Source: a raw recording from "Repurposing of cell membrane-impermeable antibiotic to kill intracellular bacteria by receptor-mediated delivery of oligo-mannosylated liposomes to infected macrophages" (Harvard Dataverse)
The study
The authors make gentamicin-containing liposomes with or without oligomeric mannose on their surface and inject 1 nL into the hindbrain ventricle of zebrafish larvae about 48 h post-fertilisation. No infection is described for these larvae.

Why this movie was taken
It is one of seven recordings (three control, four mannosylated) made to compare the formulations; this is fish 4, mannosylated. The live Tg(mpeg1:Gal4-FF);Tg(UAS-E1b:nfsB.mCherry) larva is held in agarose with tricaine and PTU, head and yolk region in view, on a fluorescence stereomicroscope. Magenta: mCherry macrophages. Green: DiD (liposomes). Probable DiD bleed-through into magenta means white alone does not prove uptake. 144 frames, 10 min apart, 0 to 23 h 50 min; the first is 1 h 20 min (archive) or 120 min (paper) after injection. 2.58 µm per pixel. Each frame is one automatically chosen best-focus plane of 10 over 486 µm, so cells can blur or vanish through focus alone. Contrast is fixed, without bleaching correction. Inferred artefacts: alignment borders, a slight shift at 5 h 20 min, blur from about 18 h, a jump and refocus at about 22 h 40 min.

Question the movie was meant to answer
How do the liposome signal and the macrophages change over time, and do they come to coincide?

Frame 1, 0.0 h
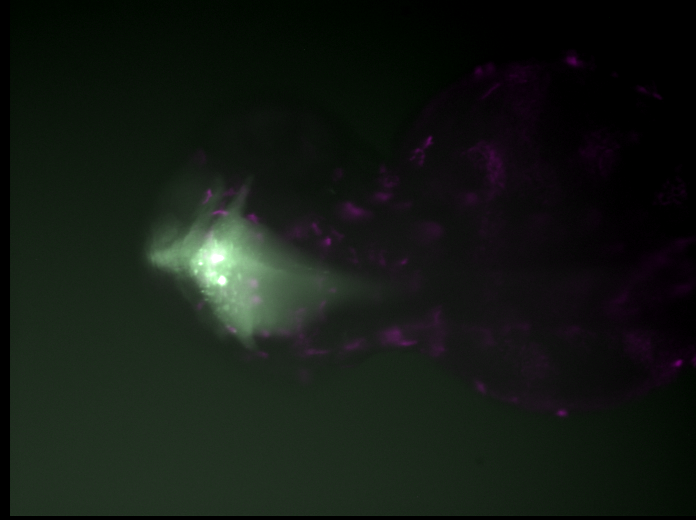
The hindbrain ventricle, a fluid-filled brain cavity, is serving here as a depot for mannosylated liposomes. DiD, which reports liposome lipid rather than gentamicin, fills a kite-shaped space that narrows toward the trunk and extends forward, probably into the midbrain ventricle. So by one to two hours after injection the liposomes have already spread from the injection site through connected cerebrospinal fluid spaces.

Within this haze, dense puncta and two saturated clumps cluster in the front of the cavity. They could be aggregated liposomes, particles stuck to the ventricle lining, or liposomes already concentrated in cells. Their white cores do not settle this, since DiD probably bleeds into the mCherry channel.

mCherry-labelled macrophages are mostly elsewhere: scattered over the yolk, between yolk and head, and along the ventricle margins, some elongated as patrolling cells often are. A few rounded, blurred ones overlie the cavity, at uncertain depth. At this age, macrophages from the yolk are known to roam the tissues and seed the brain as microglia, engulfing particles they meet. Mannose is meant to engage their mannose-binding receptors. The experiment asks whether macrophages gather at the depot and acquire DiD. At this point most liposome signal is still diffuse and macrophage-free.

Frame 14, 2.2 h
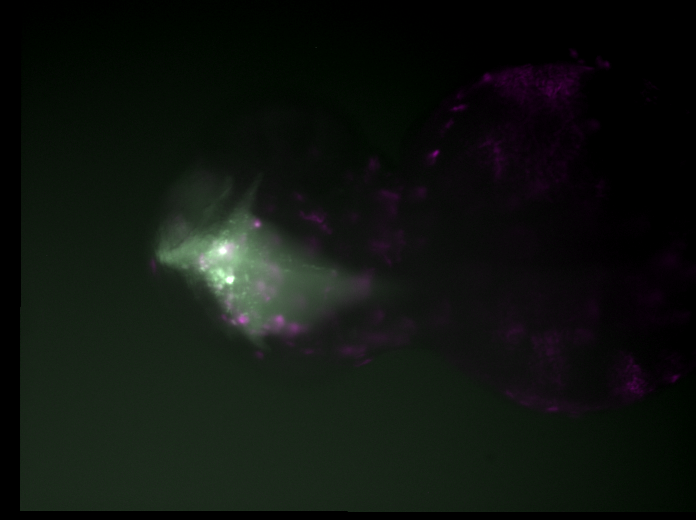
Macrophages are probably beginning to gather at the liposome depot. By 1.8 to 2.2 h, more mCherry cells lie along the ventricle's lateral edge and over its cavity than at the start, several of them rounded and bright. Macrophages between head and yolk also change shape and position, so the population is motile, but no cell can be followed from there into the ventricle at this sampling. The focal plane also moved toward the depot, sharpening cells at 1.8 h, so part of the apparent increase may be cells already present.

The diffuse DiD haze dims mainly where it was densest, by about a quarter at the front of the cavity, and hardly at all in mid-cavity. Such uneven loss points to local spreading, sticking to the lining or uptake rather than to bleaching alone, though focus could contribute. Fine puncta now stand out across the cavity and in a line toward the trunk. The two dense clumps, which lie side by side across the front of the ventricle, keep roughly their places; the one farther from the macrophage-rich lateral edge looks smaller. That favours anchored material over freely drifting aggregates. Some macrophages now touch or overlap the DiD puncta, but this is proximity, not yet demonstrated engulfment.

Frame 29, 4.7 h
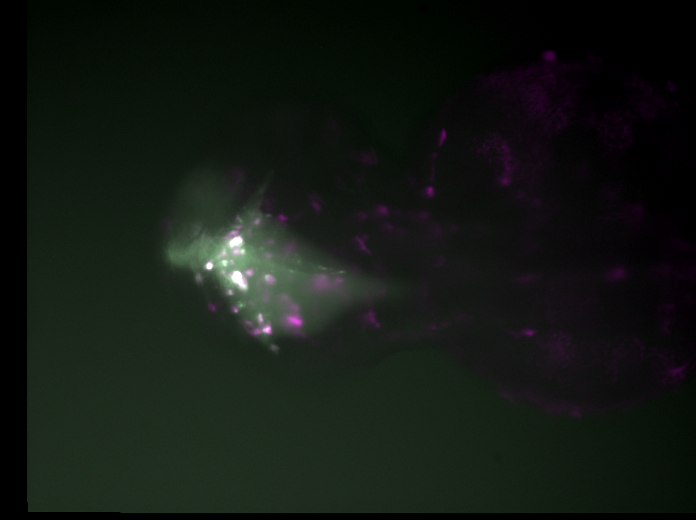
Macrophages are now probably collecting liposomes, and one can be watched filling. A macrophage settles at the front tip of the ventricle by 2.5 h and keeps its place in every frame to 4.7 h. Over that time its local DiD signal rises about 2.6-fold while its mCherry rises only about 1.2-fold. Focus would brighten both labels alike, and the bleed-through expected here runs from DiD into mCherry, so the cell is most likely taking up liposomes, or at least gripping them tightly.

More widely, fine DiD speckle gives way to fewer, cell-sized bodies carrying both labels: about four at 2.2 h, eight at 3.2 h and thirteen at 4.7 h. They appear along the front and lateral margins, some at the edge of the haze, which keeps fading at the front.

The two large clumps persist, shrinking and changing outline around 3.5 to 4.3 h and enlarging again by 4.7 h. They also move apart, from about 70 µm at 3.2 h to 90 µm at 4.7 h. This weakens my earlier view of anchored material; loaded macrophages may be joining them, but both labels are saturated there.

Uptake is uneven: a bright macrophage over the lateral cavity remains mostly mCherry-only, and the line of puncta toward the trunk persists, probably stuck to the lining and not yet cleared. Whether mannose drives this needs the control fish.

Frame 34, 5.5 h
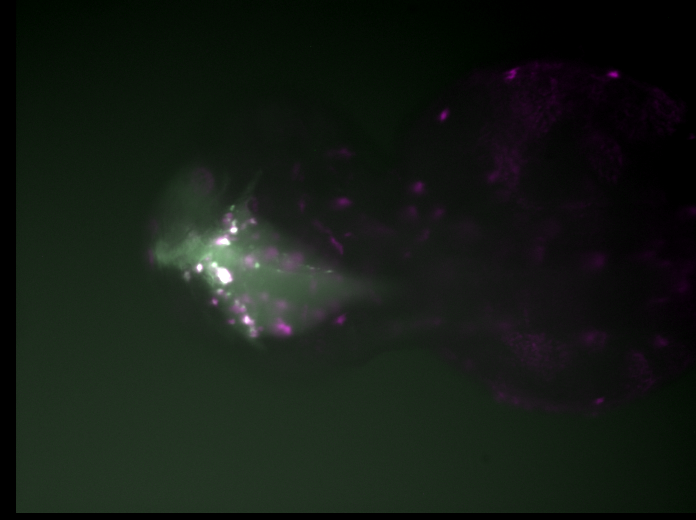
The loaded cells keep rearranging, while the slow transfer of liposome from fluid to cells barely advances. The dense clump farther from the bright lateral macrophage lengthens at 5.2 h and divides at 5.3 h; by 5.5 h it lies as two separate bodies carrying DiD and mCherry, the outer one already moving off along the margin. The clump on the macrophage's side stays put but changes outline. Such splitting and reshaping fits small groups of motile, liposome-laden macrophages better than one inert aggregate, though a focus change and the small shift at 5.3 h could separate overlapping cells.

Along the lateral margin, double-positive bodies remain in a row, probably macrophages working along the lining. More blurred, mostly mCherry-only cells appear over the cavity from 5.3 h; because they coincide with that shift, they do not establish new recruitment. The bright lateral macrophage still shows little DiD, so presence at the depot does not guarantee heavy uptake.

Some DiD-only puncta and the trunkward line persist, and the haze changes little, so much liposome remains outside obvious macrophages.

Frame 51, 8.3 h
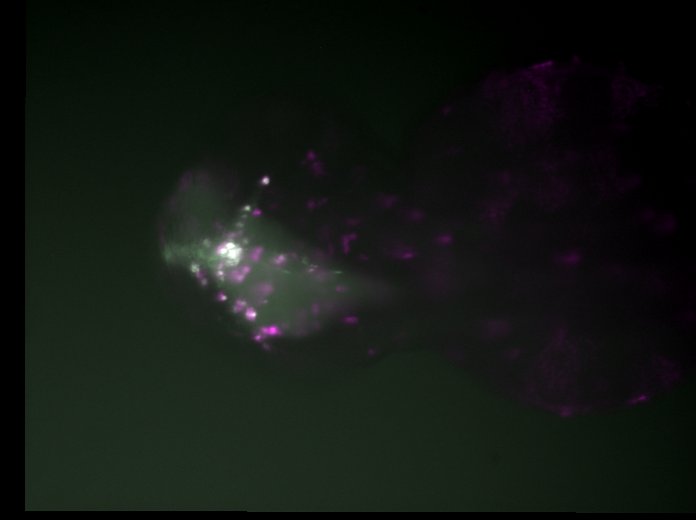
Liposome-laden macrophages are probably regrouping, and at least one may be leaving the ventricle. The two dense clumps at the front draw together, from about 80 µm apart at 5.5 h to under 60 µm at 7.3 h. They break up into many small bodies at 7.7 to 7.8 h and form a single granular DiD-rich cluster, edged by mCherry, from 8.0 h. Crowded loaded phagocytes fit this better than inert aggregates, but the focal plane also changes, and free lipid among the cells cannot be excluded.

The body that split from the far clump can be followed through most frames along the narrow lateral extension of the depot. It waits at the margin until about 6.7 h, then moves roughly 120 µm outward in little over an hour, to a point beyond the haze at 7.8 h, where it remains at 8.3 h. It carries more mCherry than DiD bleed-through would give. This suggests a macrophage carrying liposome outward at nearly 2 µm per minute.

More mCherry cells are resolved over the cavity and between head and yolk, so recruitment is possible but confounded by focus. Several, including bright lateral ones, still show little DiD. The haze has dimmed further, consistent with uptake, clearance or bleaching, while part of the trunkward line persists.

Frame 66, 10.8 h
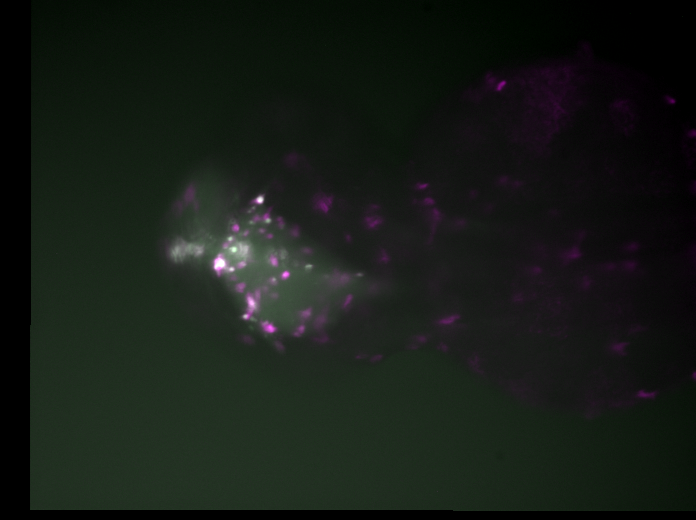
Liposome-laden macrophages appear to be spreading through the connected brain ventricles rather than exporting their cargo. The dense front cluster loosens into many DiD-rich bodies by 9.2 h. By 10.8 h a softer DiD patch remains, with macrophages around it and one very bright double-positive body at its lateral edge. This fits loaded cells moving apart, though the patch could also be a remnant of the cluster out of focus.

The forward band, probably the midbrain ventricle, also changes. It was smooth and poor in mCherry at 8.3 h; a patch carrying both labels appears there by 9.0 h and sharpens at 9.3 to 10.2 h into compact bodies with more mCherry than DiD bleed-through would give. These are probably loaded macrophages that moved forward, although focus may have revealed some already there.

The outlying double-positive cell stays put until about 9.8 h, then moves back toward the ventricle, slightly elongated on the way. This weakens my earlier suggestion that it was leaving; it looks more like a patrolling macrophage carrying liposome.

Along the lateral margin, macrophages bunch by 9.2 h and later spread again. More small mCherry bodies are resolved across the front, so gathering may continue, but focus could contribute. Many still show little DiD. The trunkward line has become sparser, through uptake or focus.

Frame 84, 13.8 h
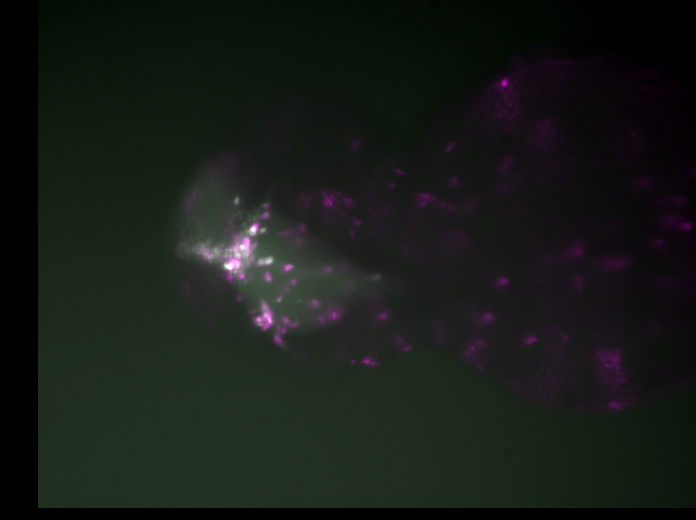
Liposome-laden macrophages are regrouping at the front of the hindbrain ventricle, so the dispersal I described at 10.8 h was temporary. From about 12.3 h, bodies rich in both DiD and mCherry pack around and over the soft DiD patch, and by 13.8 h they form a compact, irregular cluster. The bright double-positive cell at the lateral edge continues inward and reaches this group, which supports patrol rather than export. Along the opposite lateral margin, a row of macrophages also draws together by 13.3 to 13.8 h. Local cues from other phagocytes or retained lipid could hold these groups, but the movie cannot identify them.

Some cell-sized DiD bodies within the cavity and just outside its front edge show little mCherry. They could be deposits, dimly labelled macrophages or another phagocyte; focus affects their sharpness. The haze changes little and several macrophages remain DiD-poor, so uptake is still incomplete and uneven.

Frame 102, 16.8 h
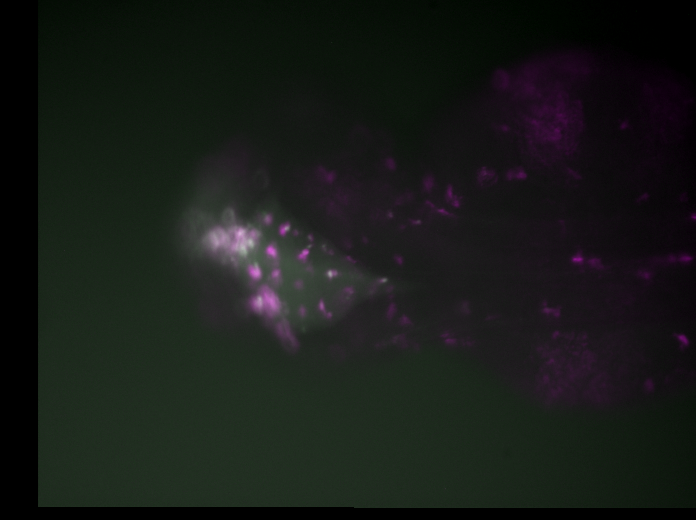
Macrophages now patrol most of the hindbrain ventricle, while the most heavily loaded ones stay concentrated at its front and lateral margin. The front cluster separates into two compact groups at 14.2 h and breaks up by 14.5 to 14.8 h into separate double-positive bodies along the front edge. Focus at the front is still sharp through this, so the loosening, within an hour, fits motile phagocytes moving apart. The broad patch seen there by 15.8 to 16.8 h is different: fine detail at the front more than halves between 14.8 and 16.8 h while the trunkward half sharpens, and rings appear. Refocusing alone could fuse the cells, so renewed crowding is not shown. The lateral group likewise seems to condense and swell from about 15.3 h, but it blurs at the same time.

From 15.3 h, small, mostly rounded macrophages are spaced across the cavity as far as its trunkward taper. They probably include cells newly brought into focus, so recruitment remains unproven. Most are dominated by mCherry, with a few DiD-rich ones among them, and the haze persists around them. Contact with liposomes therefore still does not mean heavy loading; uptake may be slow, or the remaining DiD too dilute to make these cells bright.

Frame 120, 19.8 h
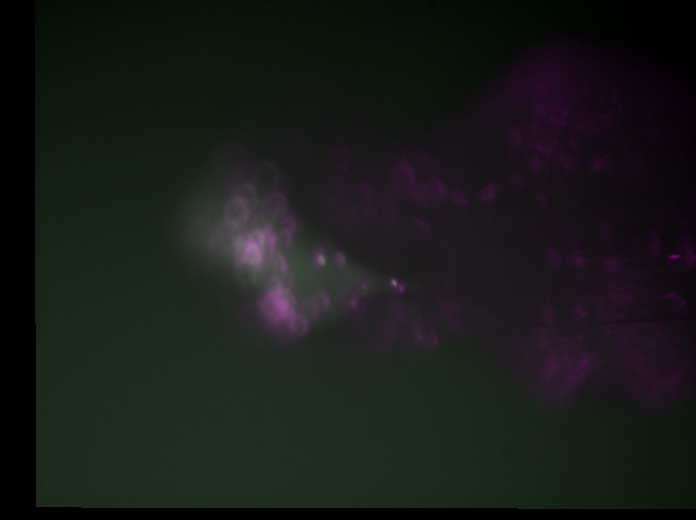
Liposome-carrying macrophages keep patrolling the hindbrain ventricle, including its narrow trunkward end, where refocusing has not hidden them. There, a bright DiD body with some mCherry beside it lies just beyond the taper at 17.8 h, is back within it by 18.3 to 18.8 h, and lies a little farther trunkward again by 19.8 h. If this is one cell, it is patrolling rather than exporting cargo. I earlier read the trunkward line of puncta as stuck to the lining; at least this bright material now looks cell-borne.

Along the front margin, macrophages form a chain between the forward cluster and the lateral group by 17.3 to 18.3 h, then crowd toward both ends, leaving fewer resolved in the mid-cavity. That may be regrouping, but defocus fuses and hides cells. It also turns cells into rings, so these are not evidence of vacuoles. Diffuse DiD persists in the cavity, so clearance still looks incomplete.

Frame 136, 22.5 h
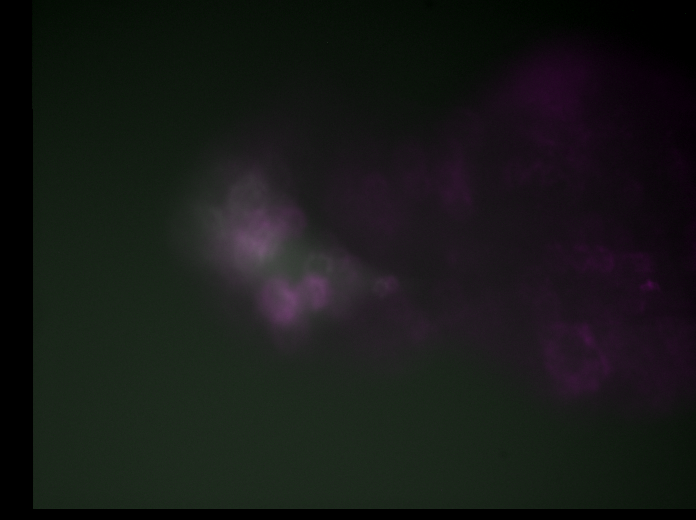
The macrophages are still redistributing within the depot, with no clear further uptake or export of liposomes. In mid-cavity, a DiD-rich body and an mCherry-rich one lie apart at 20.2 h, form one bright double-positive shape at 20.3 h, and separate bodies are seen again at 20.5 h. This was probably a brief contact or overlap in depth rather than a newly loaded cell, a reminder that a single frame of coincidence does not show uptake. By 21.7 h a band of macrophages links the front cluster to the lateral group; at 22.5 h it has parted, leaving two rounded, mCherry-rich bodies at the margin and diffuse DiD between the groups. This fits continued crowding and separation, though defocus may merge neighbours into single large shapes.

At the trunkward taper, the DiD-rich body and its mCherry neighbour repeatedly part and meet between 20.0 and 21.2 h, so they are two objects. Even while they are apart, the DiD-rich body carries more mCherry than bleed-through would give, and it keeps moving, so it is most likely a loaded macrophage meeting a liposome-poor one. It stays near the taper as it fades and becomes ring-like, a focus change that cannot be read as cargo breakdown.

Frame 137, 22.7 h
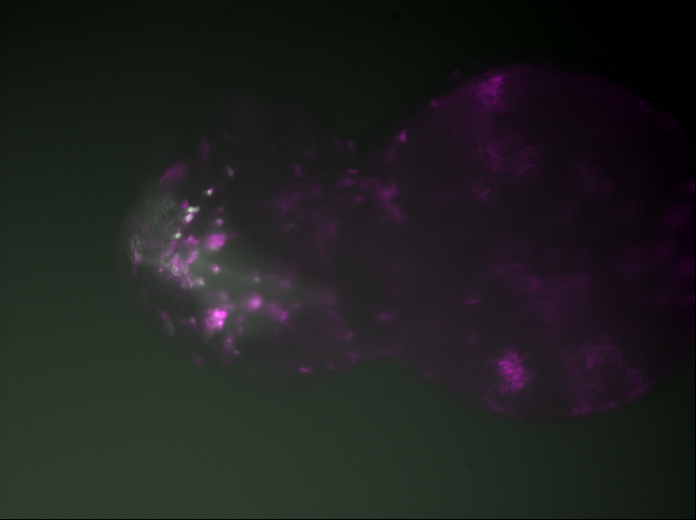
The refocused larva shows that, nearly a day on, macrophages occupy the liposome depot but share its cargo very unevenly. The whole fish shifts and sharpens within one 10 min interval, so the many newly distinct cells are revealed rather than recruited.

Allowing for the shift, the front mass of 22.5 h resolves into separate macrophages, many with only modest DiD, beside a row of compact DiD-rich bodies. Several of these bodies carry or touch mCherry, consistent with heavily loaded phagocytes, while others show little and could be deposits or dim cells. Of the two rounded shapes at the lateral margin, one is probably a tight cluster of very bright macrophages and the other a single round cell; I was wrong to read each as one body. Both are mCherry-dominated.

Faint diffuse DiD still fills the tapering cavity, so clearance is incomplete. The DiD-rich body near the taper cannot be confidently identified now, which does not mean it left.

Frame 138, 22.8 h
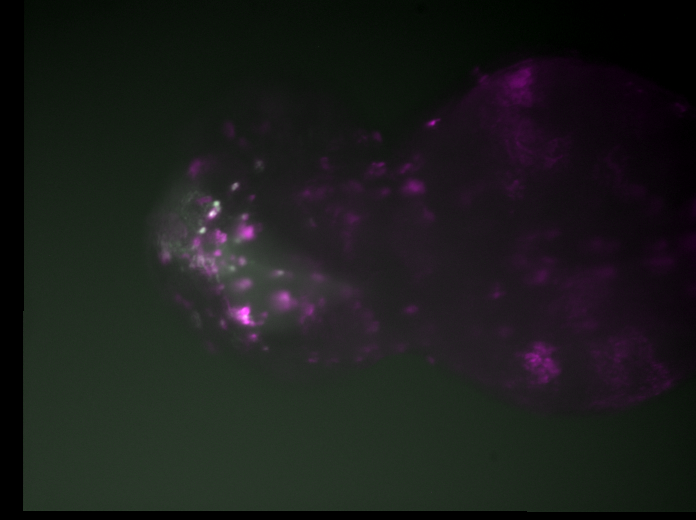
Liposome-carrying and liposome-poor macrophages still sit side by side in the depot, and ten minutes bring no clear new uptake. The whole larva has shifted again and the focal plane differs. Brain structures move by slightly different amounts, so the fish may also have tilted, and most changed positions cannot be read as migration.

Allowing for this, the bright lateral cluster and its single round neighbour keep their places. The cluster looks more compact, with a thin forward extension and small mCherry bodies around it; macrophages there may be changing shape, but sharper focus could reveal the same features. The row of DiD-rich bodies also persists. One still adjoins a body carrying both labels, while others show little mCherry. A macrophage in the mid-cavity stands out better, probably because it came closer to focus from a dim, blurred shape.

Towards the taper, a small DiD body now shows mCherry too, which suggests cell-borne liposome without proving it. Diffuse DiD remains, so clearance is still incomplete.

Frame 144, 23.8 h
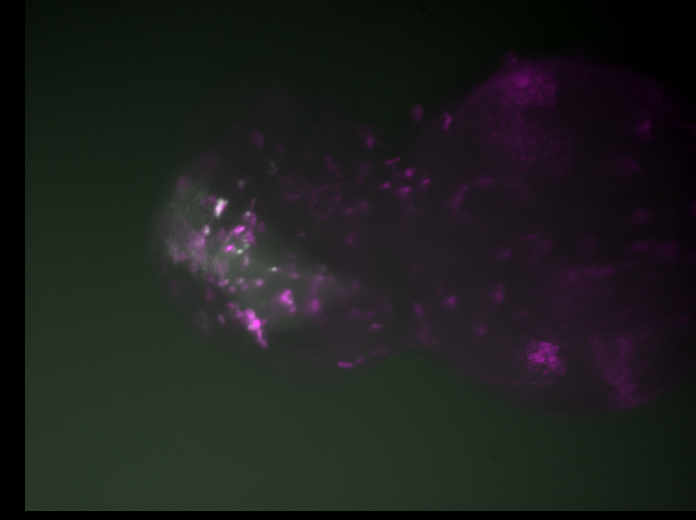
By the end of the movie, macrophages are still remodelling around a partly cleared depot. The bright lateral cluster, compact at 22.8 h, sends an arm outward and trunkward from 23.0 h and is drawn out by 23.8 h, probably as its cells crawl apart in a chain. Its neighbour, which I read as a single round cell, becomes lobed, reaches toward the cluster at about 23.3 h and then shortens, so it is a motile cell or a small group. Both carry little DiD.

The DiD-rich row lines up end to end, then its upper members become one angular double-positive body. Loaded macrophages closing together fit this, but deposits gripped by a macrophage, or overlap in depth, remain possible. Farther into the cavity, a blurred mass gives way to small macrophages interspersed with DiD bodies, largely through focus.

Diffuse DiD persists. Over the day, liposomes and macrophages therefore come to coincide only partly, and mannose's contribution needs the controls.

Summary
The hindbrain ventricle holds injected liposomes in its fluid, and macrophages act as motile phagocytes that probably concentrate some of them. At 0 h, one to two hours after injection, DiD is mostly a diffuse haze with puncta and two dense clumps side by side at the front, and most macrophages lie elsewhere. Between 2.5 and 4.7 h a macrophage at the front tip gains about 2.6-fold in DiD while its mCherry barely rises, and by 5.5 h cell-sized bodies carrying both labels line the front and lateral margins. Early recruitment is likely, but focus changes prevent a reliable count. The clumps converge into one cluster by 8.0 h, which loosens by 10.8 h as loaded bodies also appear in the forward band; groups are compact again at 13.8 h and separated by 14.8 h. One double-positive body moves about 120 µm outward between 6.7 and 7.8 h, stays until about 9.8 h, then returns by 13.8 h, so export was not established. Mid-cavity haze falls by about half by 14 h, then levels off. From about 15 h at the front, and everywhere by 18 h, blur limits interpretation. Refocused frames from 22.7 to 23.8 h show many macrophages in and around the depot, most of them DiD-poor, with some DiD-rich bodies and faint haze remaining.

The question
Partly. Liposome signal changes from mostly diffuse to dimmer and more punctate or cell-sized, while more macrophages are resolved at the depot; the two come to coincide in some bodies. The front-tip macrophage from 2.5 to 4.7 h shows this best, and 13.8 h shows double-positive clusters. The 23.8 h frame shows the limit: many macrophages carry little DiD, some DiD bodies show no mCherry beyond bleed-through, and haze persists. Engulfment is the likeliest reading, but overlap in depth prevents proof. The haze dims unevenly, so bleaching is not the only cause, but bleaching and focus prevent measurement of clearance or recruitment; the 22.5 h frame cannot be scored. Two control larvae (fish 1 and 2) also show macrophages at the depot and some double-positive bodies, so coincidence does not require mannose. Fewer such bodies were counted there, but contrast is set per fish, and one fish cannot show an effect of mannose.

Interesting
1. Macrophages at the same depot differ in DiD load (5.5, 13.8, 23.8 h). They may differ in receptors, arrival time or access to particles, and other cells may compete. Brain lymphatic endothelial cells, which sprout from about 56 h post-fertilisation, take up ventricular tracers, and their uptake is blocked by mannose-receptor ligands (PMC5457137); they are one candidate for the mCherry-poor DiD bodies. I am fairly confident of the unevenness, not its cause. Confocal tracking with receptor and lymphatic reporters or mannan competition could test it.

2. Loaded bodies gather and separate within hours, especially at the front margin. Phagocytes may signal to one another or be held by retained lipid. Confidence is moderate up to about 15 h, because focus can fuse cells. Fast volumetric tracking, with empty-vehicle and inert-bead injections, would separate these causes.

3. Several bodies at the lateral margin are DiD-rich at 5.5 h, but the cluster there is mCherry-dominated at 23.8 h. Cargo processing, cell replacement, bleaching or rising mCherry could explain this; confidence in processing is low. Photoconverting individual macrophages and following them with a lysosomal marker, a second lipid label and bleaching controls would test it.

